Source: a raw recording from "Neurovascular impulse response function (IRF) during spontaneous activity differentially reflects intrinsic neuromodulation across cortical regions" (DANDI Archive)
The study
The authors use widefield imaging of dorsal cortex in awake, head-fixed mice to compare spontaneous population neuronal calcium, haemoglobin changes and neuromodulator release, while pupil, whisking and body movement track arousal.

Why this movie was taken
It is one of many resting-state recordings, not chosen for what it shows and possibly uneventful. Female Thy1-jRGECO1a mouse with an implanted cannula; no stimulus, and no drug is mentioned for this file. One hemisphere, anterior up (may be rotated or mirrored). Left: neuronal calcium (jRGECO1a). Middle: norepinephrine (GRAB-NE). Right: total haemoglobin (blood volume). Each panel shows change from each pixel's clip median, brighter meaning more; black is outside the exposed cortex. The clip covers 54 s of a 10 Hz recording, 0.3 s per frame; in the middle and right panels every second frame is interpolated. Fluorescence was corrected for haemoglobin absorption, but vessel artefacts can remain; motion and bleaching were not corrected. Single cells are not resolved; no spatial scale. Recorded separately: pupil widest at about 14-18 s, with a smaller rise at about 34-40 s; whisking fairly steady; body movement mostly above the recording median.

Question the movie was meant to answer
How do spontaneous calcium, norepinephrine and blood volume vary over the cortex and in time, and does their relation depend on arousal?

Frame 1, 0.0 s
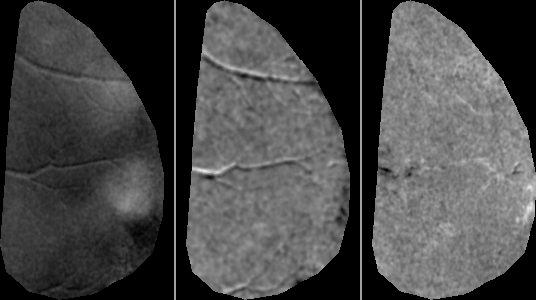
The dorsal cortex of an awake mouse is active without a stimulus, and here that activity is local. jRGECO1a reports calcium in Thy1-expressing, mostly excitatory pyramidal neurons, pooled over many cells and their processes. GRAB-NE reports extracellular norepinephrine, released by locus coeruleus axons that branch widely through cortex. Total haemoglobin follows blood volume, set largely by the tone of pial and penetrating arterioles. In other work, local firing dilates arterioles about a second later, while norepinephrine rises with arousal and tends to constrict vessels. The recording asks how these two influences combine as arousal drifts.

At this moment pyramidal neurons are most active in a compact lateral patch, probably whisker somatosensory cortex, with a weaker patch farther forward along the lateral margin. Cortex just behind the main patch is below its own median, so neighbouring areas are not rising together. Norepinephrine is nearly uniform and close to its median, giving no sign of a brain-wide release event. Blood volume is also near median, apart from a small rise at the lateral edge beside the active patch; one frame cannot tell whether that is a vascular response or an edge artefact. The paired light and dark vessel borders probably reflect slight brain movement, not transmitter release.

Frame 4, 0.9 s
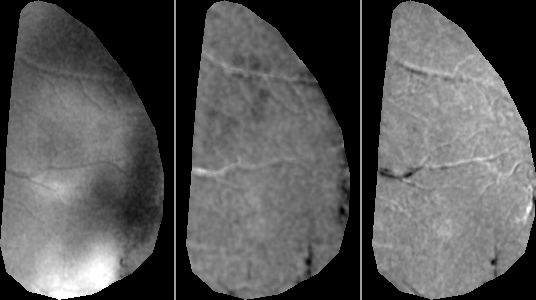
Cortical activity has moved from lateral to medial and then to posterior cortex within a second. The lateral pyramidal population, probably whisker cortex, falls quiet by 0.3 s. By 0.6 s calcium rises across medial and central cortex, strongest in a focus just behind the middle vessel. By 0.9 s the posterior margin, probably visual cortex, is by far the most active, while lateral cortex has dropped below its median. Neurons linked by long-range corticocortical and thalamic connections probably recruit one another in turn; at 0.3 s per frame, a travelling wave cannot be separated from areas switching on separately.

Norepinephrine shows no clear matching posterior rise, so a local release burst is not needed to explain this calcium event. Blood volume edges up by a similar small amount in every region, including quiet lateral and anterior cortex, so this first change is not a response to the posterior focus; local filling should lag the neurons. The lateral-edge blood signal outlasts its neighbouring patch and was already present at the start, which favours an artefact or slower vascular change. Shifting vessel contrast again suggests brain movement.

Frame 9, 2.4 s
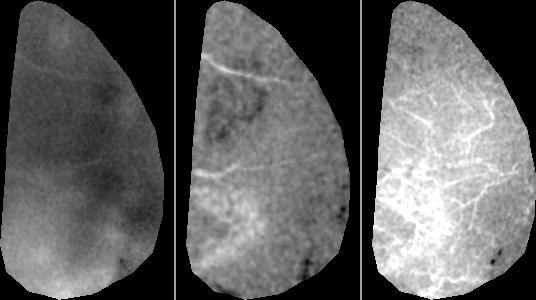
Blood is filling posteromedial cortex, where pyramidal neurons have been active for more than a second, as expected from neurovascular coupling. Activity there and at the posterior margin drops sharply at 1.5 s but does not end: calcium rebounds at 2.1 s, and at 2.4 s it is still about 3% above median posteromedially and 4-5% at the posterior margin, while medial and lateral cortex are quiet. Blood volume has already risen across the hemisphere by 1.2 s. Fine pial branches, probably arterioles, stand out from 1.5 s, and by 2.4 s posteromedial tissue has gained most, about 3 µM. This order suggests that arterioles dilated and the capillary bed then filled. The match is only partial: the posterior margin has the strongest calcium but a smaller blood rise, and the early rise also reaches quiet cortex, so local activity alone may not set the response.

GRAB-NE dips across the hemisphere at 1.8 s and recovers by 2.4 s, highest in posteromedial cortex and lowest in an anteromedial patch. Uneven release is possible, but posteromedial GRAB follows blood, as haemoglobin over-correction would make it, and anteromedial GRAB opposes it, as under-correction would. Blood rises anyway, so constriction does not dominate here.

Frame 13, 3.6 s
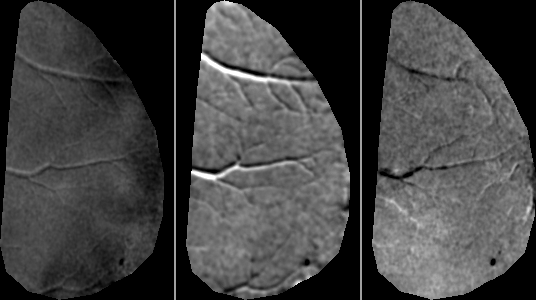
Blood is leaving posteromedial cortex almost as quickly as it arrived: the tissue rise has already shrunk at 3.0 s, and by 3.6 s most of the hemisphere is near its median. Calcium there fades over the same interval, from about 3% above median at 2.4 s to median by 3.0 s, with blood trailing only slightly. The dilating drive has probably ended and the arterioles are regaining tone, although so close a pairing leaves room for a shared systemic influence. One fine posteromedial branch, probably an arteriole, stays raised longest. Movement contrast along the large vessels makes their own diameter changes unreadable.

Meanwhile pyramidal neurons fire in brief local bursts: a compact posterolateral focus at 3.0 s, then a more anterior patch at the lateral margin at 3.3 s, both gone by 3.6 s. These lateral areas are probably somatosensory, perhaps driven by ongoing whisking or body movement. Neither has yet produced a clear local blood response.

The GRAB-NE rise and dip fade alongside the blood signal. This strengthens haemoglobin contamination as an explanation, although norepinephrine clearance could also flatten the pattern.

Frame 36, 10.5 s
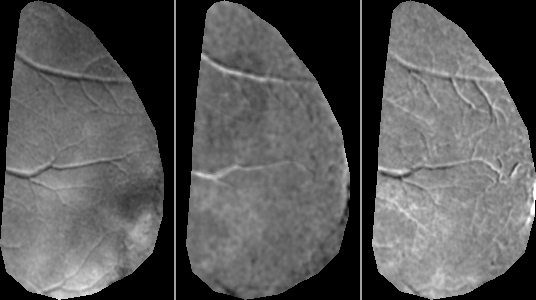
Pyramidal activity has changed from small, brief bursts to a broad rise. Between 4.8 and 9.3 s, separate lateral and posterolateral patches, probably somatosensory, switch on and off at changing sites while neighbouring cortex stays low. Medial and posterior cortex start to rise at about 9.6-9.9 s, and by 10.5 s calcium is high across both, with a strong posterolateral focus; a lateral patch and the anterior pole remain lower. This resembles the event at 0.9 s, so the same linked areas may be recruited repeatedly, probably through shared cortical or thalamic input.

Blood has already responded. It fluctuates without clearly following the small bursts, which perhaps recruit too few neurons, but between 9.6 and 10.2 s it gains about 0.9 µM posteromedially and less anteriorly, within a second of the broad calcium rise.

GRAB-NE wanders between its median and about 1.3% below it, so no cortex-wide norepinephrine surge is visible before the pupil peak at 14-18 s. The anteromedial dip and slight posteromedial rise that return by 10.5 s share the map of the blood rise, so uneven haemoglobin correction explains them better than patchy release.

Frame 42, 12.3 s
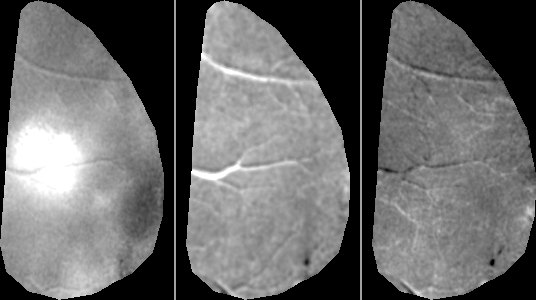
A strong, synchronous population burst has just begun in medial cortex, on top of a hemisphere-wide activation that has lasted about two seconds. Medial pyramidal calcium is already 2-3.5% above its median from 10.5 to 11.7 s and about 5% at 12.0 s; by 12.3 s a large area around the middle vessel reaches nearly 10%, the top of the readable range. This is probably limb or trunk sensorimotor cortex, perhaps engaged by body movement; shifting vessel contrast fits some brain movement, but not this broad tissue signal. Before it, small bursts come and go anterolaterally at 11.1-11.4 s and at the lateral margin at 11.7 s; far-lateral cortex stays near its median during the burst.

GRAB-NE climbs across the hemisphere between 11.4 and 12.0 s. This precedes the medial burst but comes more than a second after the broad calcium rise, so locus coeruleus release probably accompanied or followed a wider activation as the pupil dilated, rather than starting it.

Blood stays modestly raised in posteromedial cortex, plausibly following the broad calcium event, and slips just below median anteriorly by 12.0 s. That shift is too small to show constriction or to produce the GRAB-NE rise. The medial burst has had no time to raise blood.

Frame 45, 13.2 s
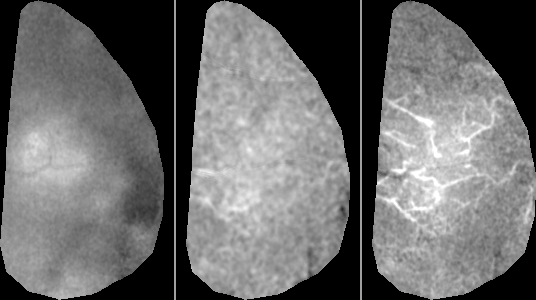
Arterioles are now dilating over and around the medial cortex that burst about a second ago, the clearest neurovascular response so far. Medial pyramidal calcium stays very high through 12.6 s and shrinks from 12.9 s, but at 13.2 s it is still almost 6% above its median; firing probably fell earlier, because jRGECO1a decays more slowly than spiking. Far-lateral and anterior cortex are much lower.

Blood volume rises sharply in fine, branching pial vessels between 12.6 and 13.2 s, with less gain in the tissue between them. Active neurons, interneurons and astrocytes can all release dilators. The response extends into lateral branches beyond the calcium focus, which suggests dilation conducted upstream along arteriole walls, as in stimulated awake mice (PMC7481125). The large middle vessel, probably a vein, does not fill with them.

GRAB-NE remains about 1.5% up across the hemisphere, so any constriction by norepinephrine is not preventing this local dilation. Its medial excess overlies the calcium burst at 12.6 s, before blood rises, so local release or jRGECO1a light leaking into this channel could contribute (3-9% crosstalk with a similar sensor pair, PMC11177117). By 13.2 s the excess traces the blood pattern, pointing to haemoglobin over-correction.

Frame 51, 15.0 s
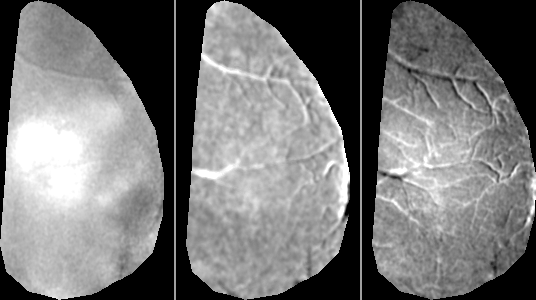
Medial pyramidal neurons keep firing in repeated, multi-area volleys, so the fall at 13.2 s was a pause. From 13.5 s, calcium rises in medial foci on both sides of the middle vessel and in a posterolateral patch, with a brief far-lateral flash; a posterior patch, perhaps visual, peaks near 14.1 s. Medial cortex surges at 14.4 s, drops at 14.7 s and peaks more broadly at 15.0 s, when the whole hemisphere is about 6% above its median. Body movement may drive this limb or trunk sensorimotor cortex; brain movement, evident from reversing vessel contrast, could exaggerate the fastest swings.

Blood fills tissue between the dilated arterioles by 13.8 s, holds until 14.4 s and eases by about a quarter by 15.0 s while medial neurons remain active. Anterior cortex loses a similar amount and falls below its median, so a hemisphere-wide decline is probably superimposed on a maintained medial response. Norepinephrine constriction could drive that decline as the pupil nears its peak, but the 14.4-15.0 s volleys may also be too recent to have raised blood. GRAB-NE levels off at about 1.5-1.7%, somewhat higher medially, where blood and calcium residue could add; its bright vessels are motion artefacts, not release.

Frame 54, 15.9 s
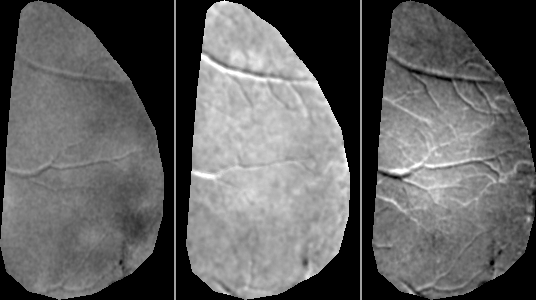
The pyramidal volley is ending across cortex while norepinephrine holds its plateau, so the two signals now separate. At 15.3 s calcium shifts from medial cortex into a band reaching anterolaterally. It shrinks to medial foci by 15.6 s, and by 15.9 s most cortex is down to about 2% above its median, with far-lateral and posterolateral cortex lowest. Spiking probably stopped earlier, through local inhibition or loss of shared input.

GRAB-NE stays at 1.7-1.9% across the hemisphere as the pupil nears its peak. It gains anteriorly where blood is falling, which under-corrected haemoglobin absorption could produce, but it also stays high medially while blood drains there, where over-correction would lower it. Widespread locus coeruleus release fits the plateau better than haemoglobin residue alone.

Blood around and just behind the middle vessel drains from about 1.8 to 1.3 µM and levels off, while anterior cortex stays low. The 14.4-15.0 s volleys therefore bring no second filling like the one after 12.3 s, yet the medial territory stays about 1.2 µM above the hemisphere. Local dilation probably persists where neurons were active, and constriction or falling pressure may lower blood everywhere.

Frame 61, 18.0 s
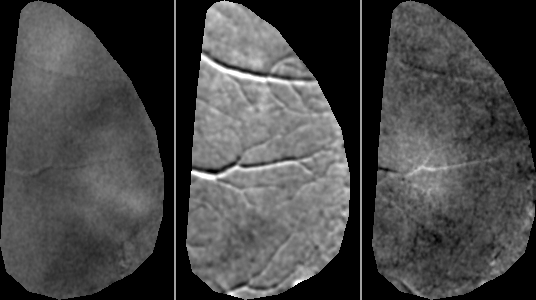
Medial pyramidal neurons burst again, and norepinephrine then begins to fall. Calcium surges at 16.2 s in small foci ahead of the middle vessel, merges across the vessel by 16.5 s, then concentrates just behind it by 16.8 s. By 17.4 s this population is quiet and two lateral-margin patches, probably somatosensory, are active instead; a diffuse lateral band and weak anterior activity follow at 18.0 s. Posterior cortex falls below its median, so recruitment remains selective.

Arterioles and tissue around the medial site brighten again by 17.4 s, about a second after the burst began. The gain is about 0.7 µM, much less than after 12.3 s, and the rest of the hemisphere shares part of it. By 18.0 s raised blood has contracted to a compact medial territory, with most surrounding cortex below median. Residual norepinephrine constriction or reduced local activity could explain that surround.

GRAB-NE stays high through 16.8 s, then falls toward median, suggesting that release slowed and transporters are clearing it. Its posterior dip overlaps low blood, so haemoglobin over-correction remains possible. The middle vessel's lateral stretch now appears blood-filled, making my vein label less certain.

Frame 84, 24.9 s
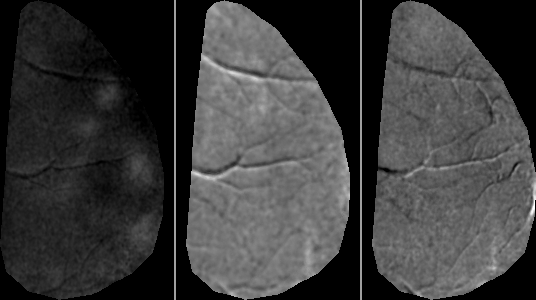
Blood volume drops and rebounds across the whole hemisphere as the main arousal episode passes, while pyramidal activity moves to brief lateral bursts. Blood reaches its deepest trough so far at 18.6 s, about 1.7 µM below median, and is 1 µM above it by 19.8 s, most strongly around the medial arterioles. Medial calcium is near median meanwhile, so local firing did not cause this refilling. Further troughs follow at 21.6 and 24.6 s. The first comes two to three seconds after the norepinephrine plateau, as delayed constriction would predict, but such rapid rebounds suggest vasomotion or a systemic change as well.

Lateral-margin populations, probably somatosensory, fire at 18.6, 21.3, 22.5 and 24.6 s while anterolateral or central cortex is often low; at 24.9 s only small foci remain. None of these bursts brings focal filling beyond the hemisphere-wide swings, so coupling seems weaker there; the bright lateral edge remains ambiguous.

GRAB-NE does not decline steadily: it is high at 19.2 s, low at 20.4 s, raised at 21.0-21.6 s and low at 22.2 s. Renewed release is plausible at first, but reversals within about a second, partly opposite to blood, suggest under-corrected haemoglobin or another optical fluctuation.

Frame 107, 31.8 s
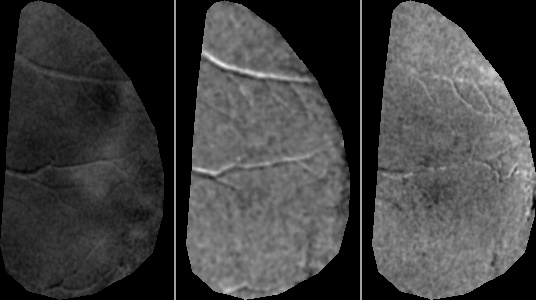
Cortex is in a lower-amplitude state between arousal episodes: lateral and posterior pyramidal populations take turns, medial cortex produces no large burst, and from 28.8 s calcium lies 1-2% below median almost everywhere. Calcium rises at the anterior pole, centrally and posterolaterally at 26.1 s, along the lateral margin at 27.3 s, then in a posterior patch, perhaps visual, at 28.2 s. At 29.4-30.6 s a posterolateral population falls well below median while its lateral neighbour stays active; local inhibition or loss of thalamic drive could silence it. By 31.8 s it has recovered slightly above its surroundings.

Blood peaks across the hemisphere at 25.8 s, about 1 µM above median, and is below median by 26.4 s. It reaches a shallow low at 29.4 s, and by 31.8 s anterolateral and lateral cortex is slightly fuller than cortex behind the middle vessel. The peak follows almost no broad calcium, so slow vasomotion or a systemic change probably drives it; the later gradient is too small to assign to lateral firing.

GRAB-NE swings between about 0.5% above median at 28.2 s and 1.4% below at 31.2 s. At 29.4 s it falls with blood, as haemoglobin over-correction would predict; the vessels are not displaced then, so brain movement is not an obvious cause. With the pupil steady or narrowing, these swings give little evidence of release.

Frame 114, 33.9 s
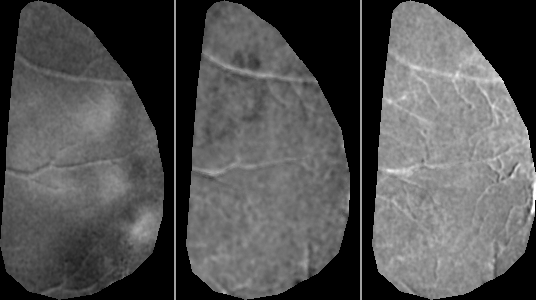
Pyramidal activity is building again from lateral bursts into multi-area recruitment, just before the second, smaller pupil rise. Calcium rises at 32.1 s in small foci along lateral cortex and behind the middle vessel. By 32.4 s it forms a lateral band with a strong posterolateral focus. By 33.0 s that band is below median, while a more medial focus and a posterolateral-margin patch are active, so excitation probably gives way to local inhibition or lost input. At 33.9 s medial, central and anterolateral populations rise together, leaving posterior cortex low.

Blood volume recovers across the hemisphere from 33.0 s, and fine pial branches, probably arterioles, stand out by 33.6 s. This precedes the broad calcium rise, so that rise cannot have caused it. The 32.4 s burst may contribute, but the spread to anterior cortex suggests slow vasomotion or a systemic change as well.

GRAB-NE shows no broad surge. An anteromedial dip, including small spots beside the anterior vessel, returns by 33.3 s; its recurring site favours a local optical artefact over patchy release.

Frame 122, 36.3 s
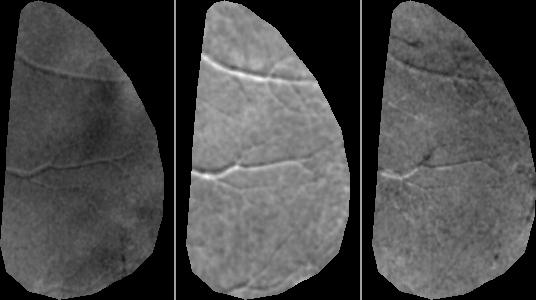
Cortex is entering its second arousal episode: GRAB-NE rises across the hemisphere as a pyramidal volley ends and blood volume is low. The 33.9 s calcium rise weakens at 34.2 s. Activity rebuilds across most cortex from 34.5 s, including posterolaterally and just behind the middle vessel, reaches posterior cortex, probably visual, by 35.1-35.4 s, and is nearly gone by 36.3 s, leaving anterolateral cortex low.

Blood fills the hemisphere at 33.6-34.2 s but drops below median by 34.8 s. Fine anterior arterioles lose their signal by 35.4 s, and anterior cortex stays lowest. GRAB-NE is still low at 34.8 s and climbs broadly afterwards, so norepinephrine probably did not start this fall; it may prolong it by constricting arterioles. The broad calcium rise brings no clear tissue filling a second or two later, so slow vasomotion or constriction may be masking coupling.

GRAB-NE is highest at 36.0 s, about 0.8% above median and less than half the first episode, and is already easing at 36.3 s. Blood barely changes between 35.4 and 36.0 s, so haemoglobin residue alone cannot explain the climb; locus coeruleus release with the pupil rise fits better.

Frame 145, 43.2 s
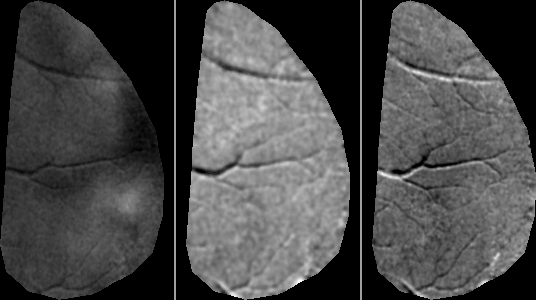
Pyramidal firing alternates between broad and local bursts during the second arousal episode, while blood volume falls and rebounds across the hemisphere with little regard to where neurons fire. At 36.9-37.2 s medial, anterolateral and lateral populations rise together. A posterolateral population, probably somatosensory, fires at 38.7-39.0 s; by 40.2 s calcium is about 2.5% below median across cortex. Anterolateral cortex then fires at 41.1 s, the posterolateral site at 42.0 s and a wider lateral band at 42.3 s.

Blood is low at 37.2 s, near median at 37.8-38.4 s, about 1.5 µM below it at 39.6 s, above it at 40.8 s, and low again at 42.6 s, with fine pial branches, probably arterioles, dimming in the troughs. No burst brings clear focal filling, so local coupling is masked or weak. Swings this fast suggest vasomotion or a systemic pressure change in addition to any norepinephrine constriction.

GRAB-NE averages slightly above median while the pupil is wider and peaks at 38.4 s, about a second before the deep trough. It then reverses repeatedly, high at 40.2 and 43.2 s and low at 41.4 s, too quickly for confident release and clearance. The anteromedial site that dipped earlier brightens in spots as blood falls, strengthening the case for local under-correction of haemoglobin.

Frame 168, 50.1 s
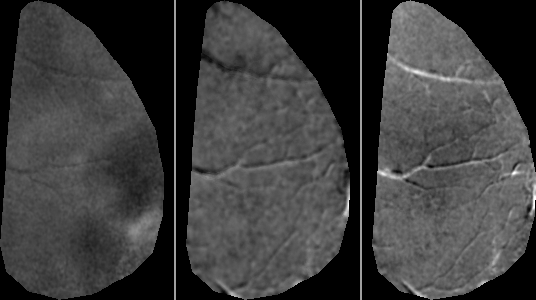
Pyramidal firing stays mostly lateral and posterolateral while GRAB-NE drifts unevenly downward as the pupil narrows. GRAB-NE is high at 43.2 and 44.4 s but falls 0.8% below median between them, and after further swings it is lowest at 49.8-50.1 s. The 45.6 s dip coincides with a large brain movement; the 43.8 s dip does not, but blood falls and recovers with it, so residual haemoglobin signal or another optical fluctuation is likely. Slowing release and reuptake could explain the drift, not the rapid reversals.

The posterolateral population, probably somatosensory, is active at 43.2 s, quiet at 44.4 s, then active again at 45.6 and 46.8 s. A strong lateral burst at 47.4 s coincides with low medial calcium; weak central activity follows at 47.7 s, nearly all cortex is low at 48.0-48.9 s, and by 49.2-50.1 s activity is concentrated in a posterolateral-margin focus beside suppressed neighbours. Shared input and local inhibition could shape this alternation.

Blood is low at 43.8 and 47.4 s and recovers most broadly at 48.6 s; by 50.1 s it is near median anteriorly and about 0.8 µM low medially. No clear focal filling follows the calcium bursts, so slow vasomotion or systemic changes probably still dominate.

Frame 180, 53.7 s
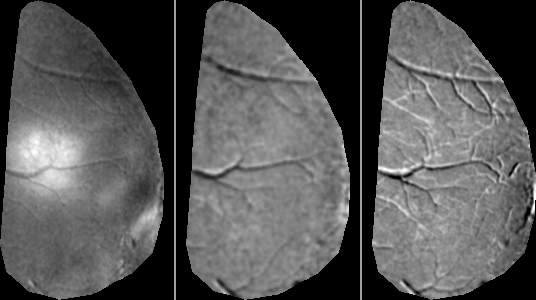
Medial pyramidal neurons fire a strong burst again, after a deep fall in blood volume. First, at 50.7-51.3 s, activity widens from the posterolateral margin to most of the hemisphere, strongest in posterior cortex, perhaps visual, at 51.0 s. Calcium is low nearly everywhere by 52.5 s, appears medially at 52.8 s, weakens, then concentrates around the middle vessel by 53.7 s, the sensorimotor site recruited at 12.3 s.

GRAB-NE rises by about 0.5% at 51.0 s, together with the broad calcium rise, but is back below median by 52.2 s and stays within about 0.4% of it afterwards. There is thus no sustained norepinephrine rise before this burst, unlike the one from 11.4-12.0 s, and no pupil peak is listed here. Body movement may contribute; vessels are most displaced at 52.8 s.

Blood falls from 50.7 s to a trough at 52.2-52.8 s, deepest medially at about 2 µM below median, though the recently active posterior margin falls less, perhaps through local dilation. It recovers across the hemisphere by 53.4 s, before the 53.7 s burst, so that burst did not cause the recovery; vasomotor rebound or a systemic change is plausible, and the small 52.8 s medial rise may add. Displaced vessel edges prevent a claim of dilation.

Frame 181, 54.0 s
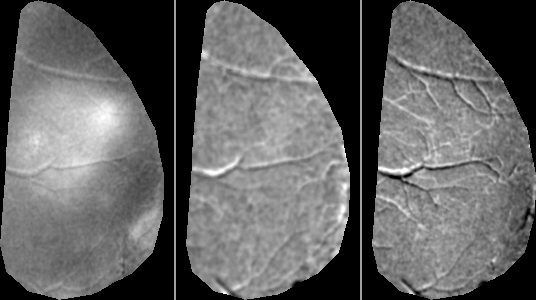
The medial pyramidal burst spreads within 0.3 s into a broader volley reaching anterolaterally. Medial calcium loses its brightest core but remains about 6% above median on average, with a small medial focus, while cortex ahead of the middle vessel brightens and a new strong focus appears anterolaterally, probably in forelimb or face sensorimotor cortex. The anterior pole and most posterior cortex stay much lower. At 15.3 s a medial burst also passed into an anterolateral band, so these areas probably share corticocortical or thalamic drive, perhaps engaged as limbs and face move together.

GRAB-NE tissue signal rises to about 0.9% across the hemisphere, without a clear matching focus, so no local release is needed. A single final frame cannot separate broad norepinephrine release from the rapid fluctuations seen earlier, and its reversed vessel contrast reflects brain movement. Fine pial branches remain visible, but tissue blood volume is flat or slightly lower anteriorly. Any dilation driven by this volley would come after the clip ends, leaving its coupling untested.

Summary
In awake mouse cortex, pyramidal neurons fire in changing groups, locus coeruleus axons release norepinephrine broadly, and arteriolar tone sets blood volume. In this movie, neurons mostly alternated between local lateral or posterolateral bursts and broader recruitment (0.6-2.4, 9.9-16, 33.9-35.7, 36.9-37.2 s). Medial, probably sensorimotor, cortex burst strongly at 12.3, 14.4-15.0, 16.2-16.8 and 53.7 s, and the last volley reached anterolateral cortex at 54.0 s.

GRAB-NE rose across the hemisphere between 11.4 and 12.0 s, held at 1.4-1.9% until 16.8 s around the pupil peak, and then drifted back. It averaged only about 0.3% above median at 36-40 s, with the smaller pupil rise. Other swings reversed within about a second and are not reliable signs of release.

Blood filled pial branches and medial tissue about a second after the 12.3 s burst, and less strongly after 16.2 s. It also fell and rebounded hemisphere-wide (18.6-19.8, 24.6-25.8, 39.6-40.8, 52.8-53.4 s) without matching calcium, probably through vasomotion, constriction or systemic pressure.

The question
Partly. Calcium varies most in space and fastest. Norepinephrine is nearly uniform and its trustworthy changes take seconds. Blood volume combines local filling with hemisphere-wide swings. In 2 s averages, GRAB-NE follows the pupil closely (correlation 0.86), calcium moderately (0.48) and blood hardly (-0.17); another recording from this mouse gives 0.94, 0.71 and -0.54, so wider pupils can accompany lower blood.

Medial blood follows medial calcium by about 0.6 s before 21 s (correlation 0.66) and hardly afterwards. The early bursts were also larger, and medial blood declined through the 14.4-15.0 s volleys, so arousal level alone does not predict coupling.

GRAB-NE needs caution. Posteromedially it follows blood and anteriorly it opposes it, the marks of over- and under-corrected haemoglobin. In a control mouse, a sensor designed not to respond to norepinephrine fluctuated almost as fast and rose about 2% during a movement and pupil episode. Movement alone does not explain the 12-17 s plateau here, since the strongest movement (44-46 s) brought no such rise, but two episodes in one clip cannot establish dependence or cause.

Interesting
1. Medial bursts of about 8% or more brought a local blood excess of about 1.7 µM, whereas lateral bursts of 3-5.5% (22.5, 38.7, 42.0, 47.4 s) brought little beyond hemisphere-wide changes. Coupling could differ by area, or burst size could decide: a 7% posterior burst at 51.0 s left blood there about 0.8 µM above the falling hemisphere. Confidence is low to moderate. Test: compare size-matched bursts across many recordings, or optogenetically drive each area equally.

2. GRAB-NE followed broad calcium by about 1.5 s, and by about 0.6 s in another recording from this mouse. Cortical activation may precede release, or both may follow a shared arousal input, with sensor kinetics and jRGECO1a crosstalk (3-9% with a similar pair, PMC11177117) adding. In other work, noradrenergic axon activity precedes pupil dilation by about a second (PMC5105162). Confidence is low to moderate, because one episode dominates. Test: image locus coeruleus axons beside cortical calcium, use the insensitive sensor in the same mice, and silence locus coeruleus.

3. Hemisphere-wide blood troughs came at 18.6, 21.6 and 24.6 s, faster than the roughly 0.1 Hz usually called vasomotion (PMC12715225). Breathing, pressure or vascular tone could drive them, and sampling blood every 0.6 s could disguise a faster rhythm. I am moderately confident in the swings, not in their cause. Test: analyse the full 10 Hz recording with breathing, blood pressure and arteriole diameter, with and without adrenergic blockade.

